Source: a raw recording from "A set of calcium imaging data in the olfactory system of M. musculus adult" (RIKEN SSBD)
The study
Two-photon GCaMP imaging in living adult mice of sensory neurons, their axon terminals in glomeruli, and mitral/tufted cells, comparing activity during nasal airflow and during odors at several dilutions.

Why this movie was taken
It is one trial of a series pairing two odors (acetophenone, guaiacol) with periodic or continuous airflow. Here the label indicates acetophenone 1:100 with periodic airflow, one artificial sniff per 0.6 s (inferred). Another trial has the same caption. The structures are inferred to be mitral/tufted cell dendrites in glomeruli; GCaMP variant not recorded. Both panels show the same 509 x 24 µm strip, 0.66 µm per displayed pixel. Top: fluorescence in gray, lightly smoothed. Bottom: dF/F against the mean of 47-52 s, blurred 4 µm: black no change, red +30%, yellow +80%, white +150% or more, blue -25%, cyan -50%. Excerpt from 47.0 to 68.8 s of a 76 s recording; 207 frames, 0.106 s apart, each the mean of 3 scans. Stimulus times are not recorded; odor onset near 54 s is inferred from other trials. No motion or bleaching correction; detector offset not subtracted.

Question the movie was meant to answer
Does fluorescence along the strip change around the inferred odor time, where, in which direction, and with what timing relative to the sniff cycle?

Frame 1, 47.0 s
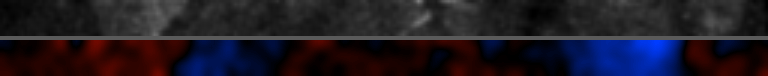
The strip probably crosses several olfactory bulb glomeruli, where the dendritic tufts of mitral and tufted cells receive glutamate from sensory axons. In general, each glomerulus collects axons expressing one odorant receptor, and its mitral and tufted cells carry the result to cortex, shaped by local periglomerular and short-axon cell inhibition. GCaMP reports calcium entering these tufts through synaptic receptors and voltage-gated channels, so it follows excitation with a lag. Airflow alone can drive sensory neurons, partly through their mechanical sensitivity; in other rodent work about half of glomeruli respond to it [PMC13116878], so pulsed air may impose a rhythm before any odor arrives. The experiment asks how acetophenone changes that rhythm: which glomeruli are excited, which are suppressed, and whether they stay locked to the sniff.

The tufts are now in the pre-odor state, but they are not uniformly quiet. One domain about 75 µm wide, a plausible size for a glomerulus, sits roughly 15-20% below its own 47-52 s mean, while much of the remaining neuropil is near or slightly above its mean. Because that mean includes ongoing activity, the dip probably marks a low point in a fluctuating tuft rather than odor-evoked inhibition. One frame cannot show whether the fluctuation follows the 0.6 s airflow cycle.

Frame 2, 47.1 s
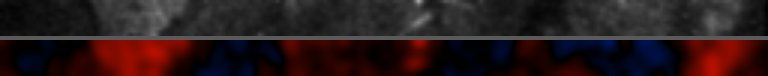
Calcium rises in several separate tuft domains within 0.1 s, before the inferred odor onset. The tuft that sat about 15% below its mean recovers most of that deficit. The bright domain toward the opposite end of the strip climbs to nearly 20% above its mean, and a smaller domain beyond the recovering tuft rises about as far. The neuropil between them changes little or dips slightly, so this is not a uniform brightening of the field.

Such a fast rise would fit a volley of sensory input from one air pulse, with glutamate depolarizing the tufts and calcium entering through receptors and voltage-gated channels. That remains a guess from a single step, since spontaneous fluctuation or slight axial movement could contribute. In the matching trial with continuous airflow, however, the bright domain and the small domain vary by only about 2-3% before odor, which favors the air pulse over the tissue's own noise. The recovery supports reading the earlier dip as a passing low point rather than sustained inhibition.

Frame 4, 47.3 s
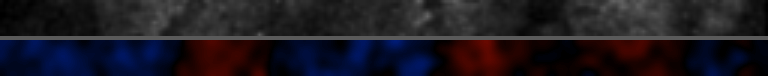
The pre-odor rise is brief and staggered between tufts. The large tuft that began about 15% below its mean lags: it is still slightly low when the bright domain at the opposite end and the small neighboring domain peak. It then goes above its mean one frame, about 0.1 s, later. By now it is back near its mean, and the other two have slipped slightly below theirs.

Different glomeruli could reach threshold at different phases of one air pulse, as tufts with different sensory input do in other recordings. The fall is fast: the small domain loses its whole elevation in one 0.1 s step, so its input was probably brief and its calcium quickly cleared. Photon noise or slight movement could sharpen that single step, but the far-end tuft falls with it while the large tuft stays up, which does not look like the whole field shifting. One excursion cannot establish sniff locking; the test is whether the same order returns near 47.7 s.

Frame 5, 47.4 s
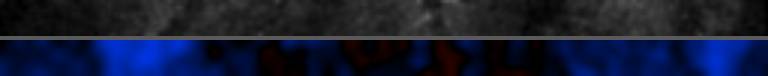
The two tufts that peaked together near 47.1 s, the bright one at the far end and the small neighbor of the large tuft, are now losing calcium together. Over 0.2 s both fall from about 10-15% above their means to roughly 15-20% below, in glomerulus-sized areas about 70 and 30 µm wide. The large tuft again lags, only now slipping below its mean. Neuropil mid-strip returns toward its mean instead of dimming, so this is not a uniform loss of light.

A decline over successive frames, matched in two separated tufts, makes photon noise unlikely, though movement remains possible. Peak to low point takes about 0.3 s, half of the inferred airflow cycle, so these tufts are probably between air pulses, with sensory glutamate input waning and calcium being cleared. Local inhibition could help. If this is sniff locking, the large tuft should reach its low near 47.6 s and the pair rise near 47.7 s.

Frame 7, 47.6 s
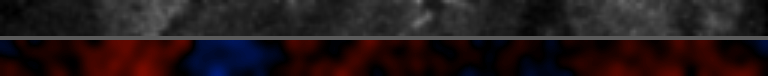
The tufts enter a second calcium rise, still before the inferred odor. The bright far-end tuft and the small neighbor of the large tuft stay about 15-20% below their means at 47.5 s, then both go above them in one 0.1 s step, by about 10% and 5%. Their previous rise was already under way at 47.0 s, about 0.6 s earlier, so a fresh volley of airflow-driven sensory input is the likely cause, though two cycles cannot prove locking.

The large tuft's dip was shallower this time, only about 10%, and it crosses its mean in the same step as the pair. At 0.1 s per frame a small lag could hide inside that step, so its delay in the first cycle is neither confirmed nor excluded. A domain about 60 µm wide beside the far-end tuft instead remains roughly 5-10% low, possibly a glomerulus with weaker or later input, or local inhibition. This contrast, and tuft outlines that stay in place, argue against sideways movement; axial movement remains possible.

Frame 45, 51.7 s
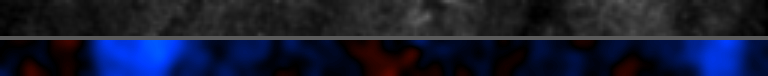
The tufts are still cycling before the inferred odor, with no sign of a lasting shift in calcium. The far-end tuft and the small neighbor of the large tuft are back about 20-25% below their means. They were similarly low near 51.0 s, rose abruptly at 51.2 s and peaked near 51.3 s. The rises at 47.6 and 51.2 s are about six 0.6 s cycles apart. The matching trial with continuous airflow has no such rhythm, so pulsed airflow rather than breathing or heartbeat is the likely driver.

The order within a cycle is repeatable. Averaged over these cycles, the small neighbor moves with the far-end tuft, while the large tuft and the domain beside the far-end tuft follow about 0.08 s later. Both are smaller and more variable: the large tuft swings by about 25% in one cycle and hardly moves in another. The mid-strip neuropil and its thin process, and the dim domain at the strip's edge, also cycle by about 5%, some 0.1 s ahead of the far-end tuft. Different glomeruli thus take different phases of the same air pulse, probably through the timing of their sensory input; slow axial movement would not readily produce tuft-specific delays.

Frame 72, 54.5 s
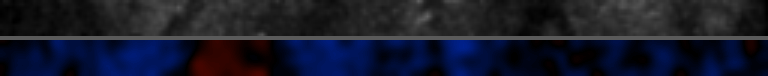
The tufts are still following the airflow cycle around the inferred odor onset, with no clear acetophenone response yet. The far-end tuft bottoms about 20-25% below its mean near 54.1 s, four 0.6 s cycles after the 51.7 s low. It then peaks nearly 20% above its mean at 54.3 s and is now falling again.

The order of calcium entry within this cycle is clear. The far-end tuft and the small neighbor cross their means first, at 54.2 s, and the large tuft follows one frame later. The domain beside the far-end tuft is still low at 54.2 s, peaks near 54.4 s about 15% up, and alone remains slightly elevated now. Its glomerulus probably receives later input or inhibition that delays its rise. Its peak is larger than in most earlier cycles, but it rose as far near 49.0 s, so this lies within its ordinary variation and need not be an early odor effect.

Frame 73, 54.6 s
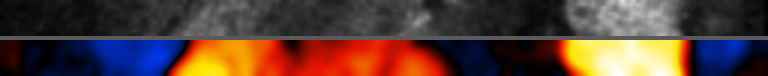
The tufts now show their first strong, glomerulus-selective response, probably to acetophenone. In one 0.1 s step the large tuft goes from near or slightly below its mean to roughly 80-130% above it, far beyond its airflow swings. The domain beside the far-end tuft climbs again instead of decaying, to about 45-65%, and mid-strip neuropil roughly 110 µm long goes from slightly low to about 30% above. A synchronized volley of glutamate from odor-activated sensory axons, amplified by voltage-gated calcium entry, would explain such a steep rise.

The far-end tuft and the small neighbor stay about 10-15% low, near the trough expected at 54.7 s. Odor therefore reaches threshold earlier in the cycle than airflow does in these tufts. For mid-strip this is close to the phase of its own faint airflow rhythm, but the large tuft and the domain beside the far-end tuft usually follow the far-end tuft and now precede it, as expected if strong odor drive shortens their latency. The low calcium in the other two need not mean odor inhibition. Contrasting neighbors and sharp borders make movement an unlikely cause.

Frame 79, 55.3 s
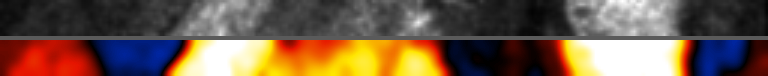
Acetophenone probably now drives a repeated response, but the glomeruli retain it differently. The mid-strip neuropil peaks around 90% above its mean at 54.7 s, falls almost to its mean by 55.1 s, then rebounds sharply to about 50-90%. The two rises are about 0.6 s apart, consistent with a fresh volley of odor-driven glutamate in each cycle and substantial calcium recovery between volleys. The same odor in continuous airflow also gives this rhythm, so the odor itself is probably pulsed. The large tuft and the domain beside the far-end tuft instead stay at least 100% up over most of their area. The dF/F display tops out at 150%, but raw fluorescence separates them: the domain dips at 55.1 s and rises again with mid-strip, whereas the large tuft peaks near 54.8 s and declines without a second rise. Its first volley probably outlasts the cycle.

The far-end tuft and small neighbor still peak near 54.9 s, about 25-30% up and higher than before odor, and are low again now, so odor has not silenced them. A domain at the strip's edge beyond the far-end tuft newly rises about 25%, perhaps a weaker or later recruit.

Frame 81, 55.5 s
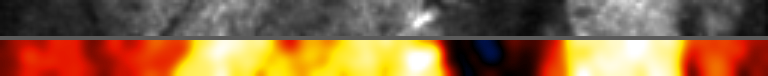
The second odor-driven volley peaks and starts to decline just as the airflow-driven tufts reach their own rise, so two groups of glomeruli are now running at different phases of the same cycle. The mid-strip neuropil climbs to about 95-150% above its mean at 55.4 s, more than in the first odor cycle, then slips to roughly 65-125%. The domain beside the far-end tuft drops just below the display ceiling after its second peak. The large tuft also drops below it, but without a second peak it is simply losing calcium.

The far-end tuft and small neighbor meanwhile go from about 10% below their means to about 30-40% above, some 0.6 s after their 54.9 s peak. That is about twice their pre-odor height. The small neighbor also pulses to acetophenone in continuous airflow, the far-end tuft only weakly, so odor drive probably adds to the airflow input in this group. The edge domain peaks near 50% with the odor group, so it looks weaker rather than later within this cycle. The stretch between mid-strip and the large tuft stays near its mean, arguing against general brightening. The larger second volley probably reflects rising odor concentration or calcium left from the first.

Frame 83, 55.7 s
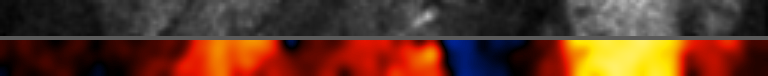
The odor-driven tufts are clearing calcium between volleys, at very different rates. In 0.2 s the domain beside the far-end tuft falls from about 90-130% above its mean to 30-50%, and mid-strip neuropil falls from 65-125% to roughly 10-40%, while the large tuft still holds about 90%. Sensory glutamate input is probably waning between pulses. The large tuft's slow decline suggests longer-lasting input or recurrent dendritic excitation there, though more strongly loaded GCaMP also decays more slowly.

The far-end tuft and edge domain also lose most of their rise, while the small neighbor holds for one frame before slipping. These unequal timings argue against general dimming.

The stretch between mid-strip and the large tuft sags about 5% below its mean, up to 10% on the side next to mid-strip. It was nearly 10% low at the same point of the previous cycle, so this is probably a small trough between pulses rather than a new suppression. Periglomerular or short-axon cell inhibition recruited by active neighbors could still contribute; a dip persisting through the next odor volley, due near 55.9 s, would favor it.

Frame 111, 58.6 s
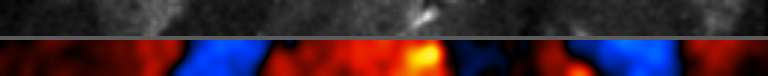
The two tufts that responded most strongly to acetophenone have gone from excitation to sustained low calcium. The domain beside the far-end tuft falls through its mean near 56.3 s and the large tuft near 56.8 s; both now sit about 20-25% low with only a few percent of rhythm left. Acetophenone probably still arrives: mid-strip neuropil jumps from about 30% to nearly 130% at 58.3 s, then falls back near 25%. The edge domain peaks with it at about 50%, and the far-end tuft and small neighbor follow about 0.15 s later, still taller than before odor.

Strong odor may have adapted these glomeruli's sensory neurons or pushed them into depolarization block, also removing the airflow-driven calcium included in their means. In other mice, suppressed mitral/tufted calcium was nearly always matched by a loss of glutamate [PMC8059884], which favors lost input over local inhibition, though this trial cannot tell them apart. Both tufts also end up low in continuous airflow, so loss of the sniff rhythm alone does not explain the drop. Bleaching or focus loss would not spare sharply bordered neighbors; a thin rim beside the large tuft still pulses by 15-20%.

The stretch between mid-strip and the large tuft rises about 15-20% with each odor volley, so its earlier dip was a passing low rather than lasting inhibition.

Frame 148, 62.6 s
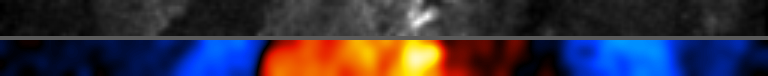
Acetophenone delivery probably ends near 60.6 s, and excitation then continues only in part of the strip. Mid-strip peaks at 60.1 s, skips its next beat and falls about 10% below its mean, then fires again at 61.1 s. The edge domain pulses once more on time at 60.7 s, then stays about 5% low. The far-end tuft keeps its 0.6 s clock through the gap, so the air pulses were not delayed. A replicate trial shows the same gap at the same time, and in continuous airflow the mid-strip rhythm stops for good there.

Mid-strip's resumed beats, from about 10-25% up to 110-125%, therefore need pulsed airflow. They probably reflect odor lingering in the nose or tubing, as suspected in other artificial-inhalation work [PMC6597857]. They come about 0.25 s after the far-end tuft's peak, where they had preceded it by 0.14 s. Lower concentration can delay mitral/tufted responses [PMC4672005], but the size of this shift is unexplained.

The stretch beside mid-strip joins in, reaching about 40% at 61.2 s. The far-end tuft's peaks drop from about 30% to 10-13% and the small neighbor barely exceeds its mean, fitting loss of an odor component and perhaps some adaptation. The large tuft and the domain beside the far-end tuft remain about 25-30% low, now for over four seconds.

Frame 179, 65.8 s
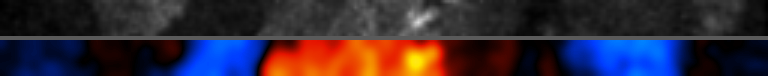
The split between glomeruli persists after the probable end of odor delivery: mid-strip tufts still fire once per air pulse, while the domain beside the far-end tuft stays almost flat about 25-30% below its mean. The large tuft is similarly low, but from about 64.7 s it gains a ripple of a few percent in time with mid-strip, perhaps the first sign of returning input. With odor probably present only as residue, this long low state looks more like lasting adaptation or block of its sensory neurons than a response to fresh odor; inhibition remains possible.

Mid-strip drive is weakening. Its peaks fall from about 120% at 62.3-63.0 s to 88-97% at 64.8-65.4 s, and calcium returns almost to its mean at 65.7 s before jumping to about 30-55% now. Clearing odor or adapting sensory neurons would both do this; the far-end tuft keeps its amplitude, so bleaching contributes little.

The far-end tuft still rises about 15% at 65.7 s, when mid-strip is lowest, and dips when mid-strip peaks. This near-antiphase timing, about 0.28 s, probably reflects separate odor- and airflow-driven inputs, though reciprocal inhibition could sharpen it.

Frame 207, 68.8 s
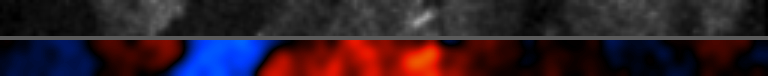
The large tuft escapes its low state step by step and regains a strong rhythm. Its peaks climb over five cycles, from 15% below its mean at 66.0 s to 6% below at 66.6 s, then about 25%, 40% and 65-70% above at 67.2, 67.8 and 68.4 s; the low points between them rise too, and it is now near its mean. Each rise coincides with mid-strip's, while the far-end tuft and small neighbor stay nearly antiphase, so the large tuft is again following the odor-linked group. A replicate trial regains this rhythm from about 67 s.

Falling residual odor could have relieved adaptation or depolarization block in its sensory neurons, and a graded return fits that. Inhibition from mid-strip is a poorer explanation, because the large tuft rises with mid-strip rather than in its gaps. The domain beside the far-end tuft remains 25-30% low and flat. If block is the cause, its receptors may be more sensitive and need a larger fall to recover.

The large tuft now clears a 65-70% rise within about 0.3 s. Its slow decline near 55.7 s therefore probably reflected prolonged input, although that rise was larger. Mid-strip continues to weaken, its peaks going from about 90% at 65.9 s to 75-80%.

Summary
Each glomerulus in this strip probably pools sensory axons expressing one odorant receptor, and its mitral/tufted tufts turn their glutamate into calcium that GCaMP reports. From 47 to about 54.5 s, several tufts cycle every 0.6 s. The far-end tuft and the small neighbor of the large tuft swing about 15-20% each way; mid-strip swings about 5%, some 0.1 s earlier. A matching trial with continuous airflow lacks this rhythm, so pulsed air drives it.

At 54.6 s, probably with acetophenone, the large tuft, the domain beside the far-end tuft and mid-strip rise steeply while the far-end tuft is low. Mid-strip then fires every cycle to 60.1 s, skips one beat, and resumes at a later phase with slowly shrinking peaks. The large tuft and the domain beside the far-end tuft fall to 20-30% below their means by 58.6 s and almost lose their rhythm, probably through adaptation, depolarization block or inhibition. The large tuft recovers gradually from about 66 s; the other does not. The edge domain pulses only from 55.3 to 60.7 s. The far-end tuft and small neighbor roughly double their peaks during this period, then drop back, the small neighbor to below its pre-odor level. Glomeruli therefore differ in timing and persistence as well as strength.

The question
The movie answers this well for place, direction and relative timing. Change is local and bidirectional: 54.6 s shows large rises beside low tufts, and 58.6 s shows two tufts below their means flanking active ones. Sharp borders and opposite signs argue against general movement or bleaching, and a replicate repeats the pattern.

The odor group peaks about 0.15 s before the airflow group until 60.3 s and about 0.25-0.3 s after it from 61.1 s. Because the odor rhythm also appears in continuous airflow, the odor is probably pulsed too, so this rhythm is not set by airflow alone.

True odor latency and sniff phase remain unknown because neither stimulus was recorded; an odor end near 60.6 s is inferred. Calcium cannot separate synaptic inhibition from lost input, and the mean includes airflow activity.

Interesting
1. Mid-strip misses a beat: its peaks at 60.1 and 61.1 s are about 1 s apart. The airflow pulse was not delayed, since the far-end tuft stays on its clock and the edge domain fires once more on time. In continuous airflow the rhythm ends there for good. Odor delivery probably stopped, and residual odor carried by air pulses drove the later beats. The gap is clear; why the phase shifts by about 0.4 s is not. Recording valve, pressure and odor concentration would test this.

2. The large tuft regains rhythm in growing steps from about 66 to 68.4 s, in phase with mid-strip, after about nine seconds low, while the domain beside the far-end tuft does not. Relief of adaptation or block as odor clears is plausible, with moderate confidence. In other mice, suppressed mitral/tufted calcium usually accompanies reduced glutamate [PMC8059884], and glomerular habituation to prolonged odor was peripheral [PMC4585128]. Imaging axon terminals across dilutions, then blocking GABA receptors, would separate these from inhibition.

3. The thin mid-strip process holds calcium longer than its surroundings: from 60.1 to 60.4 s it loses about half of its rise while the neuropil loses over 80%. The same slow tail follows odor end in continuous airflow, which makes cyclic movement a poor explanation. It may be a dendrite with slower clearance or prolonged input, with moderate confidence. A calcium-insensitive red label and faster volumetric imaging would decide.

